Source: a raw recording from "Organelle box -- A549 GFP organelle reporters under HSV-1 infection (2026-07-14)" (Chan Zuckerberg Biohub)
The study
Live A549 human lung adenocarcinoma cells, each well carrying one GFP-tagged organelle marker, are left uninfected or infected with mCherry-tagged herpes simplex virus 1 (HSV-1) at MOI 3 and imaged on a spinning-disk confocal.

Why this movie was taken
It is one of 32 infected fields (wells C6, D6) filmed with the plasma membrane marker ATP1B3; 17 uninfected fields (wells A6, B6) are the control. The collection records organelles over time with and without virus; nobody chose this field for what it shows, and it may be uneventful. This field is from infected well C6. Top left: GFP-ATP1B3, a maximum projection that may not span the cells' whole depth. Top right: label-free phase, one plane. Bottom left: the virus's mCherry, which fills infected cells, one plane. Bottom right: Hoechst (DNA), one plane. Six frames, at 0, 3, 6, 9, 12 and 15 h after virus was added; 0.351 µm per pixel. Cells can move, divide or detach unseen between frames. Fluorescence has fixed contrast with gamma 0.7, and the brightest parts can saturate; bleaching, drift and focus are uncorrected.

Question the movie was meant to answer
Do the GFP-ATP1B3 signal, cell shape, nuclei and viral mCherry change over 15 h after virus is added, and if so when and in which cells?

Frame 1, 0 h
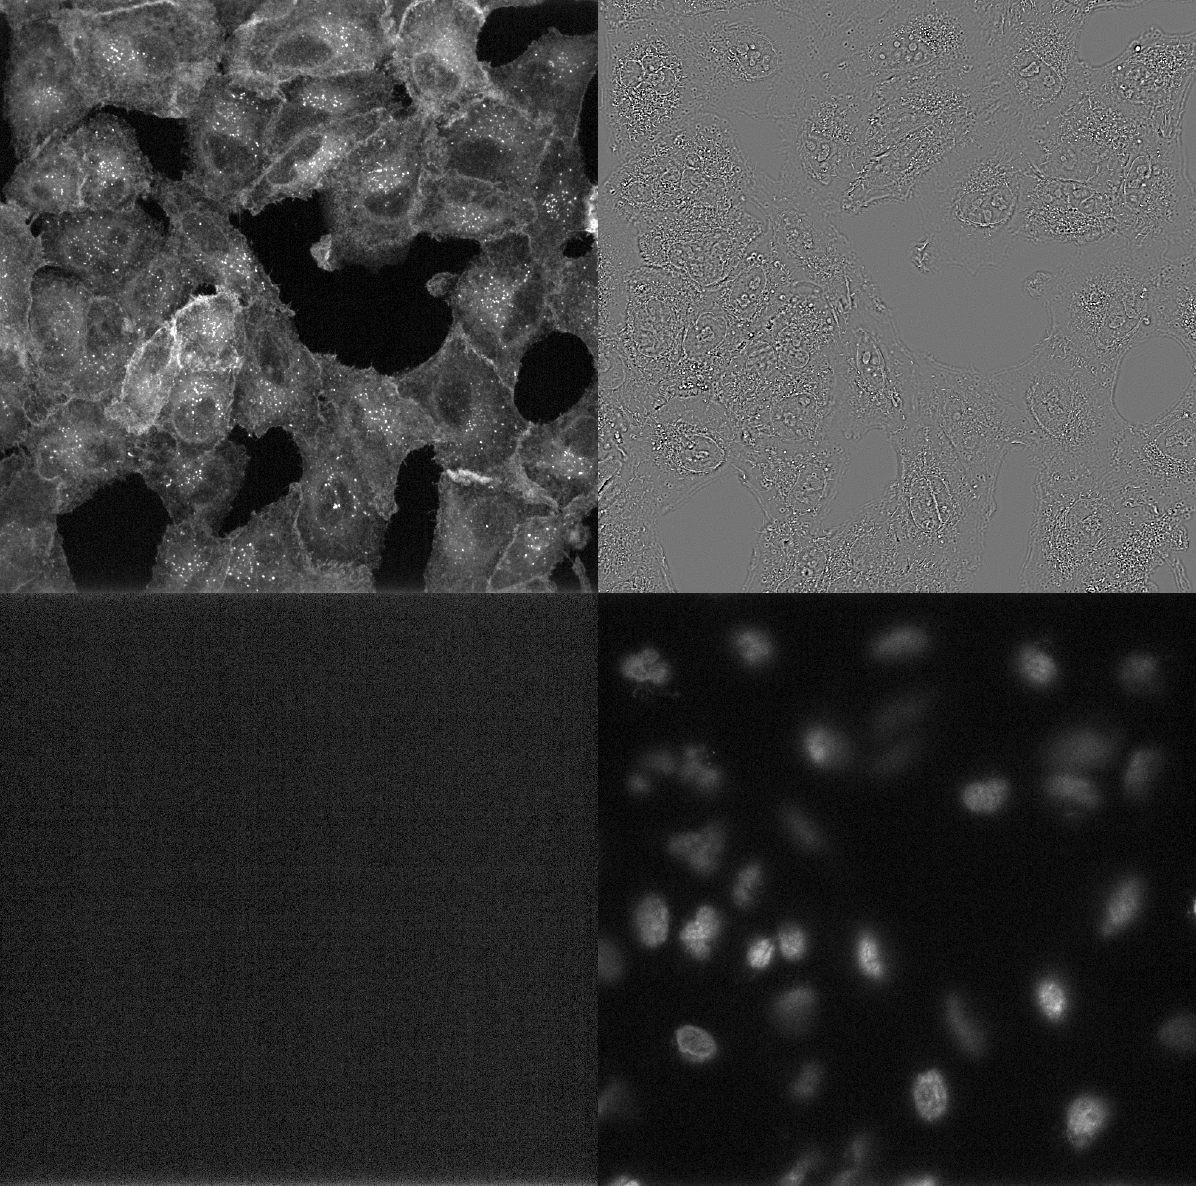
These A549 lung epithelial cells form a spread, subconfluent sheet, and they report their surface through GFP-ATP1B3, the β3 subunit of the Na,K-ATPase. In other work, β subunits help the catalytic α subunit fold and leave the ER, and the assembled pump exports sodium and imports potassium. Here ATP1B3 outlines cell borders and ruffled free edges, and it also fills bright puncta, often beside the nucleus, which are probably endosomes, lysosomes or Golgi-derived carriers. A compact cluster left of the large central gap carries more signal, from higher expression or from taller, overlapping membranes summed in the projection.

HSV-1 is known to deliver its genome to the nucleus, express genes in a cascade, replicate its DNA there and redirect host membranes and synthesis. The experiment asks whether the surface marker, cell shape and nuclei change as that programme runs, with mCherry reporting viral expression.

At 0 h no cell shows mCherry above background, as expected before viral genes have had time to produce it; this cannot show which cells have taken up virus. The cells are flat and attached, with nucleoli visible in phase. Hoechst shows textured interphase nuclei, several of them lobed already, so irregular nuclear shape alone will not indicate infection. Dimmer, blurred nuclei probably lie outside the single focal plane.

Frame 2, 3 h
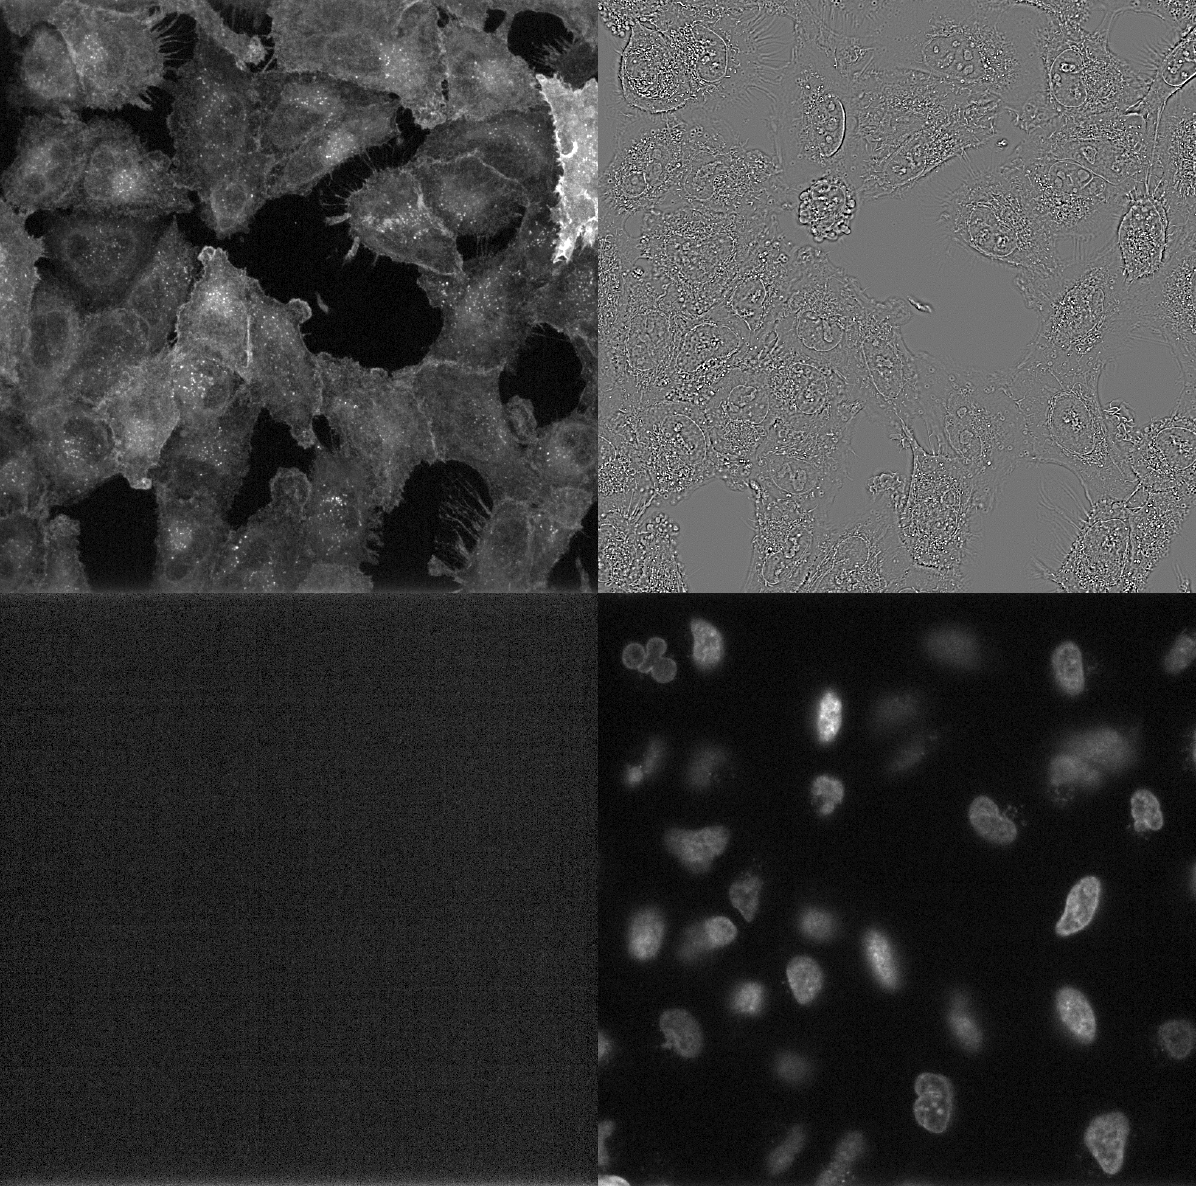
The cells have begun remodelling their adhesions, pulling back margins in some places and advancing in others, before any shows mCherry above background. Beside several gaps, fine membrane strands carrying ATP1B3 trail from cell edges over ground those cells covered at 0 h. These are probably retraction fibres, still anchored to the substrate while actomyosin draws the body inward. The cells still cover about 84% of the field, as at 0 h, whereas uninfected sheets spread into their gaps over the same 3 h. One cell at the upper left of the central gap is rounded and studded with small blebs in phase, with a compact lobed nucleus; this could be stress, early infection or pre-mitotic rounding, though its DNA lacks a clear mitotic figure.

ATP1B3 around the nuclei is dimmer by nearly a fifth, while uninfected cells held theirs, so bleaching alone is an unlikely cause. The bright puncta are also dimmer and fewer, but they fade just as much in some uninfected fields, so that part cannot be assigned to virus. The intense cell at the right edge was partly visible at 0 h and has probably moved in, rather than switched expression on. Nuclei look crisper, probably through focus; the four-lobed one was already lobed. Missing mCherry does not exclude early infection, since the reporter needs time to accumulate and mature.

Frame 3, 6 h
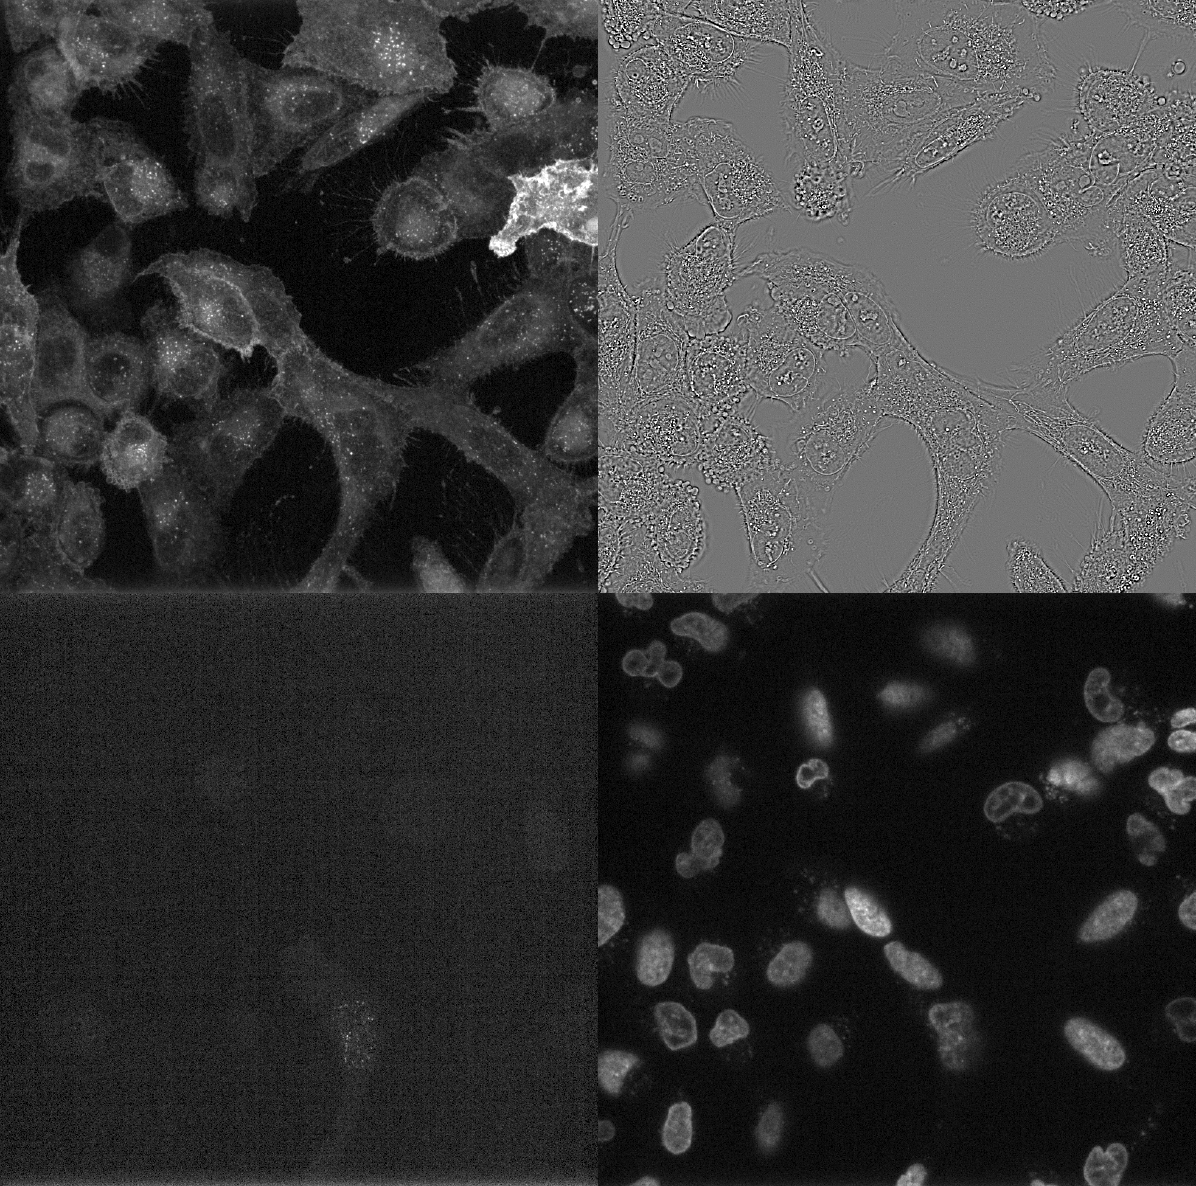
The cells are contracting on a wider scale, and viral gene expression is now visible in several of them. mCherry is clearest in the stretched cell below the central gap, as fine puncta filling the outline of its mottled, irregular nucleus plus a haze that runs along its process and over a second, elongated nucleus beside it. At least three other cells carry a faint fill: the blebbing cell, the round cell right of the gap and one near the right edge. The puncta could be reporter clustered in the nucleus or in vesicles over it; one plane cannot separate these.

The sheet is opening into rounded cells and taut, branching bridges, with ATP1B3-bearing retraction fibres left across the widened gaps; cell cover has dropped from about 84% to 69%. This suggests weakened adhesion under actomyosin tension. Uninfected fields filmed the same way become nearly confluent by this time, so imaging stress is a poor explanation and early infection a better one, although most retracting cells lack clear mCherry. Viral kinases of this family dismantle stress fibres in other work (PMC5850386), a possible route.

The blebbing cell stays rounded and undivided, its nucleus compact and rim-bright; with its faint mCherry, this makes infection likelier than pre-mitotic rounding. Several other nuclei are bent with brighter rims, including that of the faintly positive round cell, possibly from chromatin displacement, though contraction or focus could contribute. The intense ATP1B3 cell has advanced inward, supporting migration.

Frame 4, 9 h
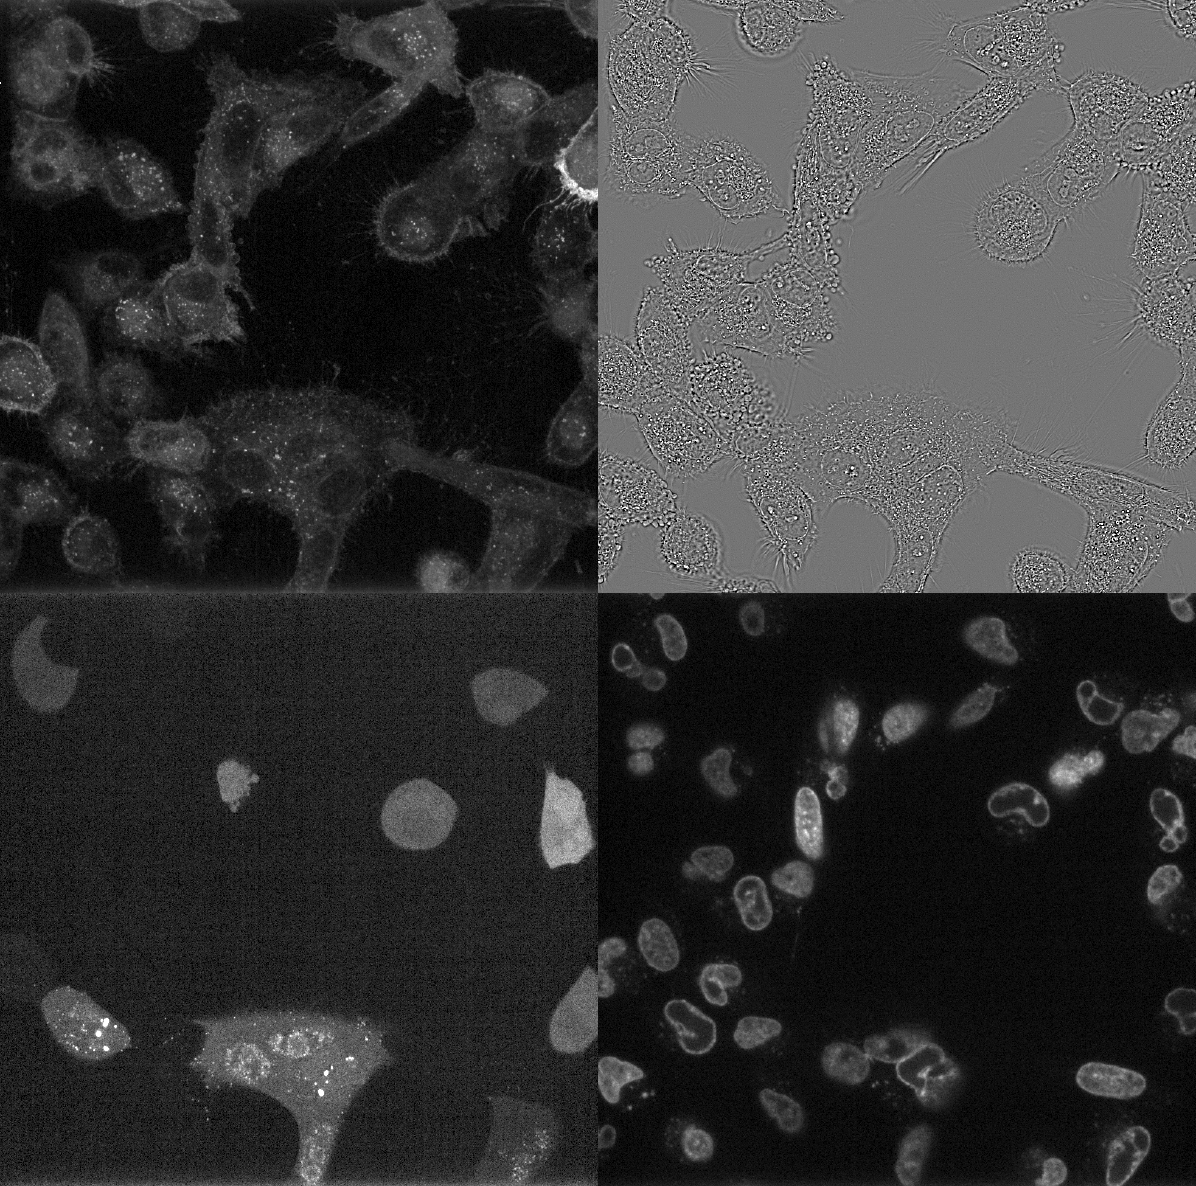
Viral gene expression has spread and strengthened from a few faint cells to about nine clear patches, and it tracks chromatin displacement. Most mCherry-filled cells have hollowed nuclei with DNA pressed to a bright rim, as in the kidney-shaped nucleus right of the central gap, whose cell was only faintly positive at 6 h. Known HSV-1 replication compartments push host chromatin outward in this way (PMC6832731), supporting that reading of the 6 h rims, and such rims stay rare in uninfected cells. One hollow nucleus at the left of the gap lacks clear mCherry, so the two signals need not appear together.

The cell that was already blebbing and faintly positive at 6 h is probably the small blebbed cell now clearly filled with mCherry, its nucleus still compact and lobed, so infection is a likely cause of its early rounding.

Below the gap, one continuous mCherry territory encloses several nuclei, with puncta within or ringing at least two and no obvious ATP1B3 border between them. One of these nuclei probably lay at 6 h in a separate, barely labelled cell just to the left, and it now shares the territory's even fill. Viral glycoprotein-driven fusion is plausible, but overlapping cells remain possible.

The diagonal bridge has given way and the gap has widened. The intense ATP1B3 cell has withdrawn toward the edge, trailing fibres, so its earlier advance was not sustained.

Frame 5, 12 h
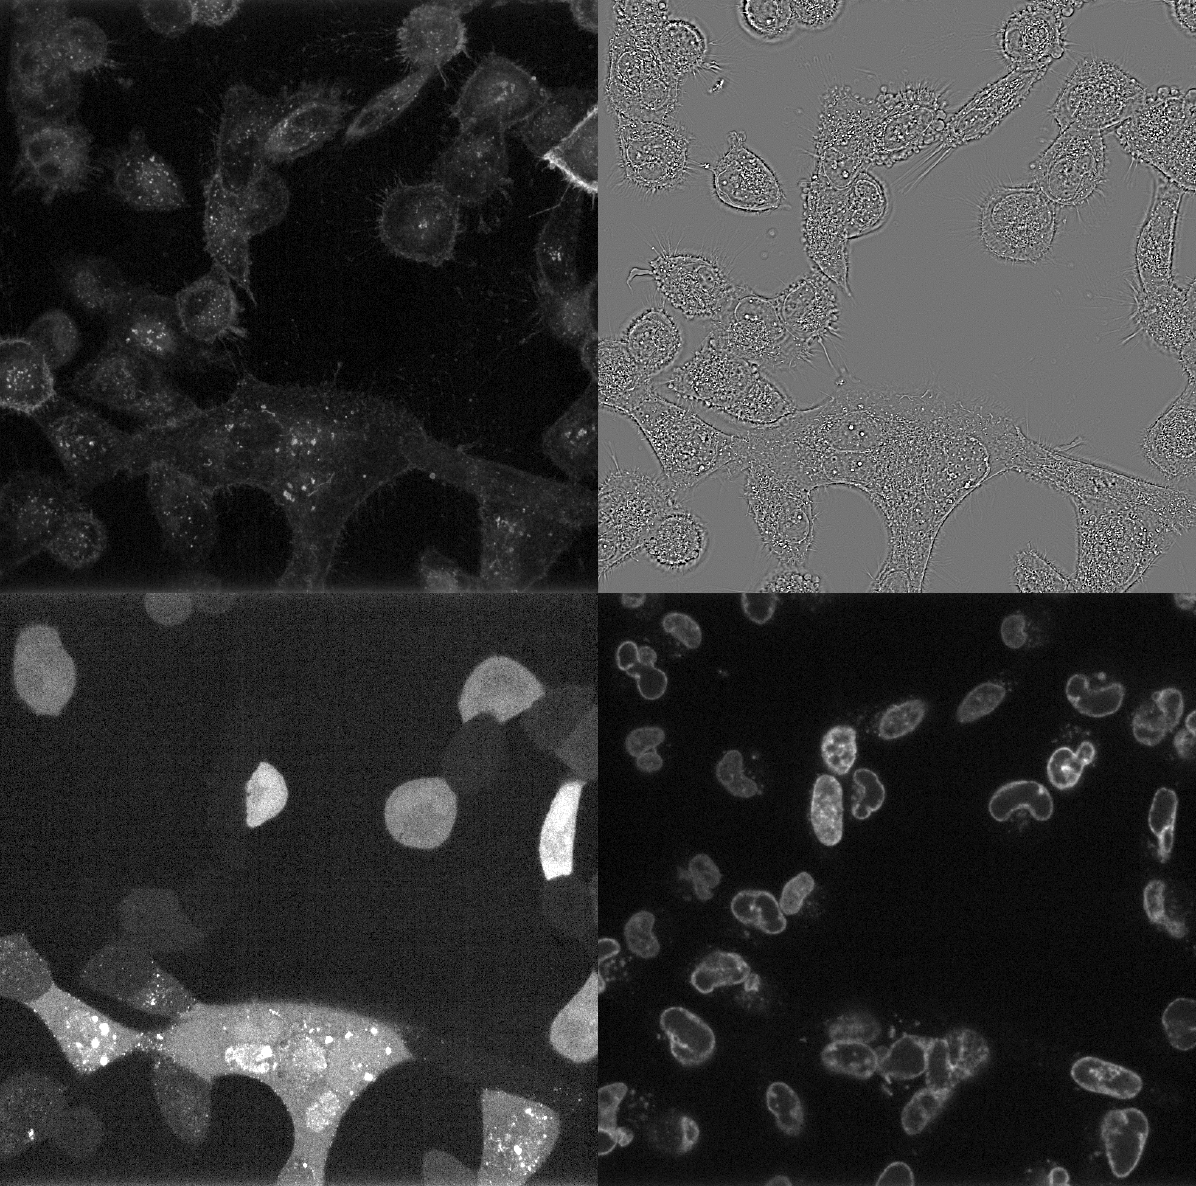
Viral expression is now both intensifying and recruiting new cells. Every cell clearly mCherry-positive at 9 h is brighter, and about ten more show a dim fill. Two of these dim cells, at the left of the gap and above the round cell to its right, have rimmed nuclei. The left one was already hollow at 9 h without clear mCherry, so chromatin displacement preceded detectable reporter there.

Below the gap, at least five nuclei now crowd inside one mCherry territory, without clear ATP1B3 borders between them. The territory has broadened leftward to meet the punctate cell through a narrow neck, strengthening the case for viral fusion, though overlap remains possible. A small ATP1B3-bright cell stood in that space at 9 h and has probably been pushed aside, since a dim, punctate mCherry cell now lies just above the neck. mCherry fills patches matching three nuclei in the territory, suggesting nuclear accumulation of the reporter.

The blebbed cell is probably the one now smooth and much brighter with a hollow, kidney-shaped nucleus. Elsewhere cells keep rounding. ATP1B3 around the nuclei has fallen to about a quarter of its 0 h level, in dim and bright mCherry cells alike, while uninfected cells lose at most about a quarter; bleaching therefore explains only a small part. Loss of new synthesis through viral host shutoff, known from other work (PMC7235440), or faster removal could explain the rest.

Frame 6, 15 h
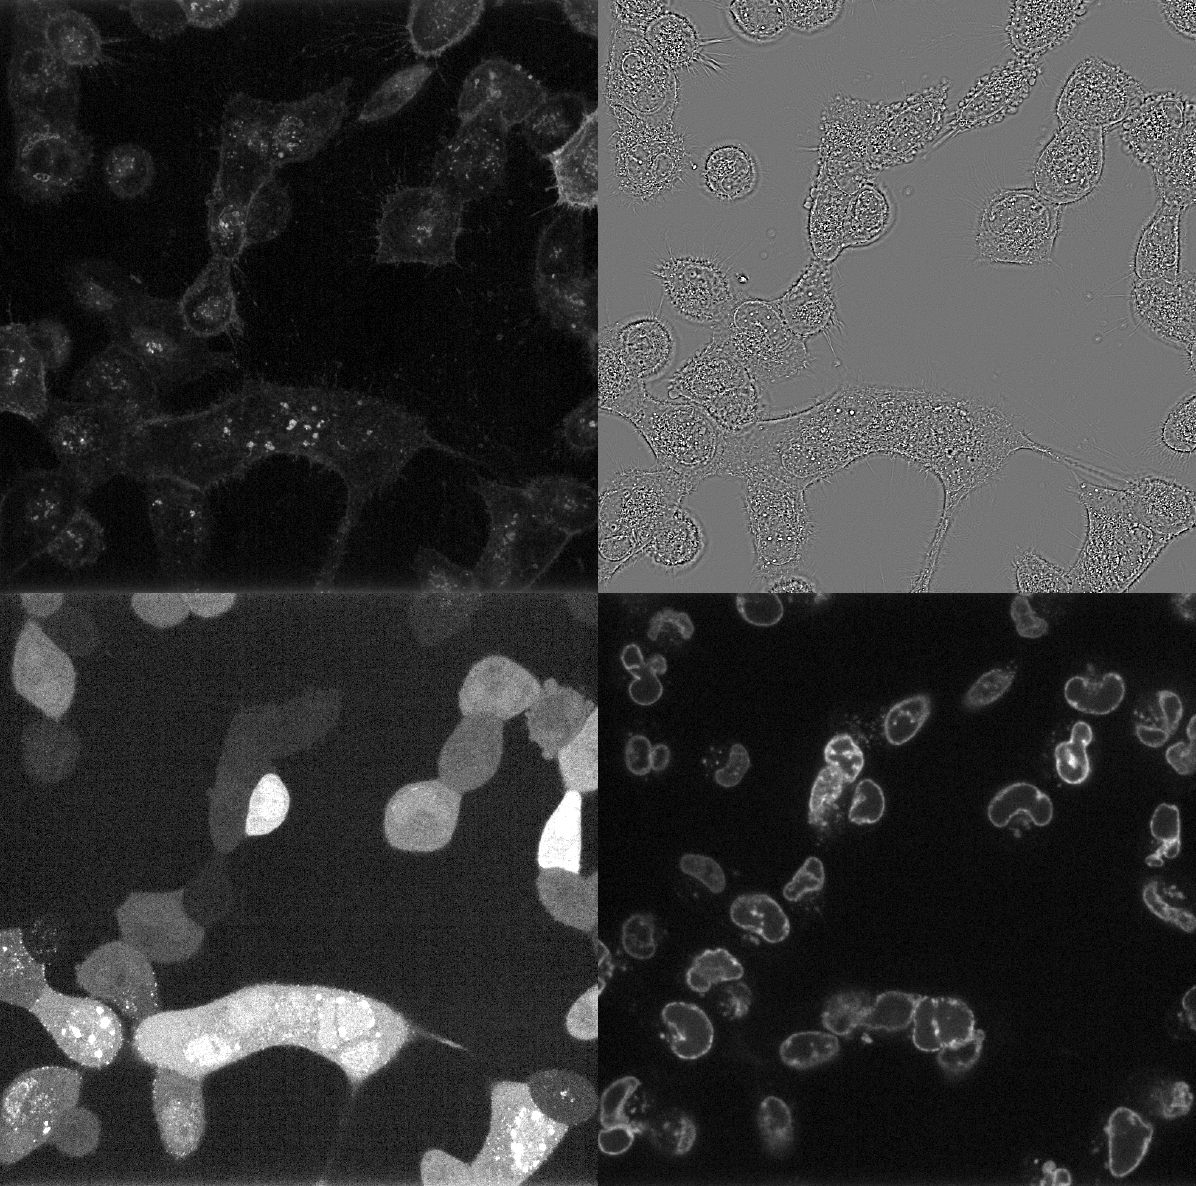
The infection has become nearly field-wide, with mCherry now over about nine in ten nuclei, and cells that expressed late are following the course of the earlier ones. The dim cells of 12 h are clearly brighter. mCherry now plainly fills the elongated group above the gap, where it was barely detectable at 12 h; one nucleus there keeps the dark cavities it already had, its neighbour is mottled, and a third has gained a bright rim. This staggering fits uneven viral entry or onset, or spread from neighbours.

The multinucleate territory has contracted into a brighter, smooth-edged band, its processes drawn into thin strands and two nuclei pressed flat against each other. mCherry picks out several nuclei, supporting nuclear accumulation. The neck to the punctate cell has parted and that cell has rounded, which weakens my 12 h case for their fusion, though a narrow fused bridge could also break.

An mCherry-positive cell at the upper right now blebs, probably from cortical contraction or injury. One isolated cell has rounded without detectable mCherry, so rounding alone still does not identify infection. ATP1B3 is now down to about a fifth of its 0 h level around the nuclei, against a loss of only 14–30% in uninfected cells. What remains lies on dim edges and in puncta clustered near nuclei, so most of the marker is lost and a residue is retained in internal compartments.

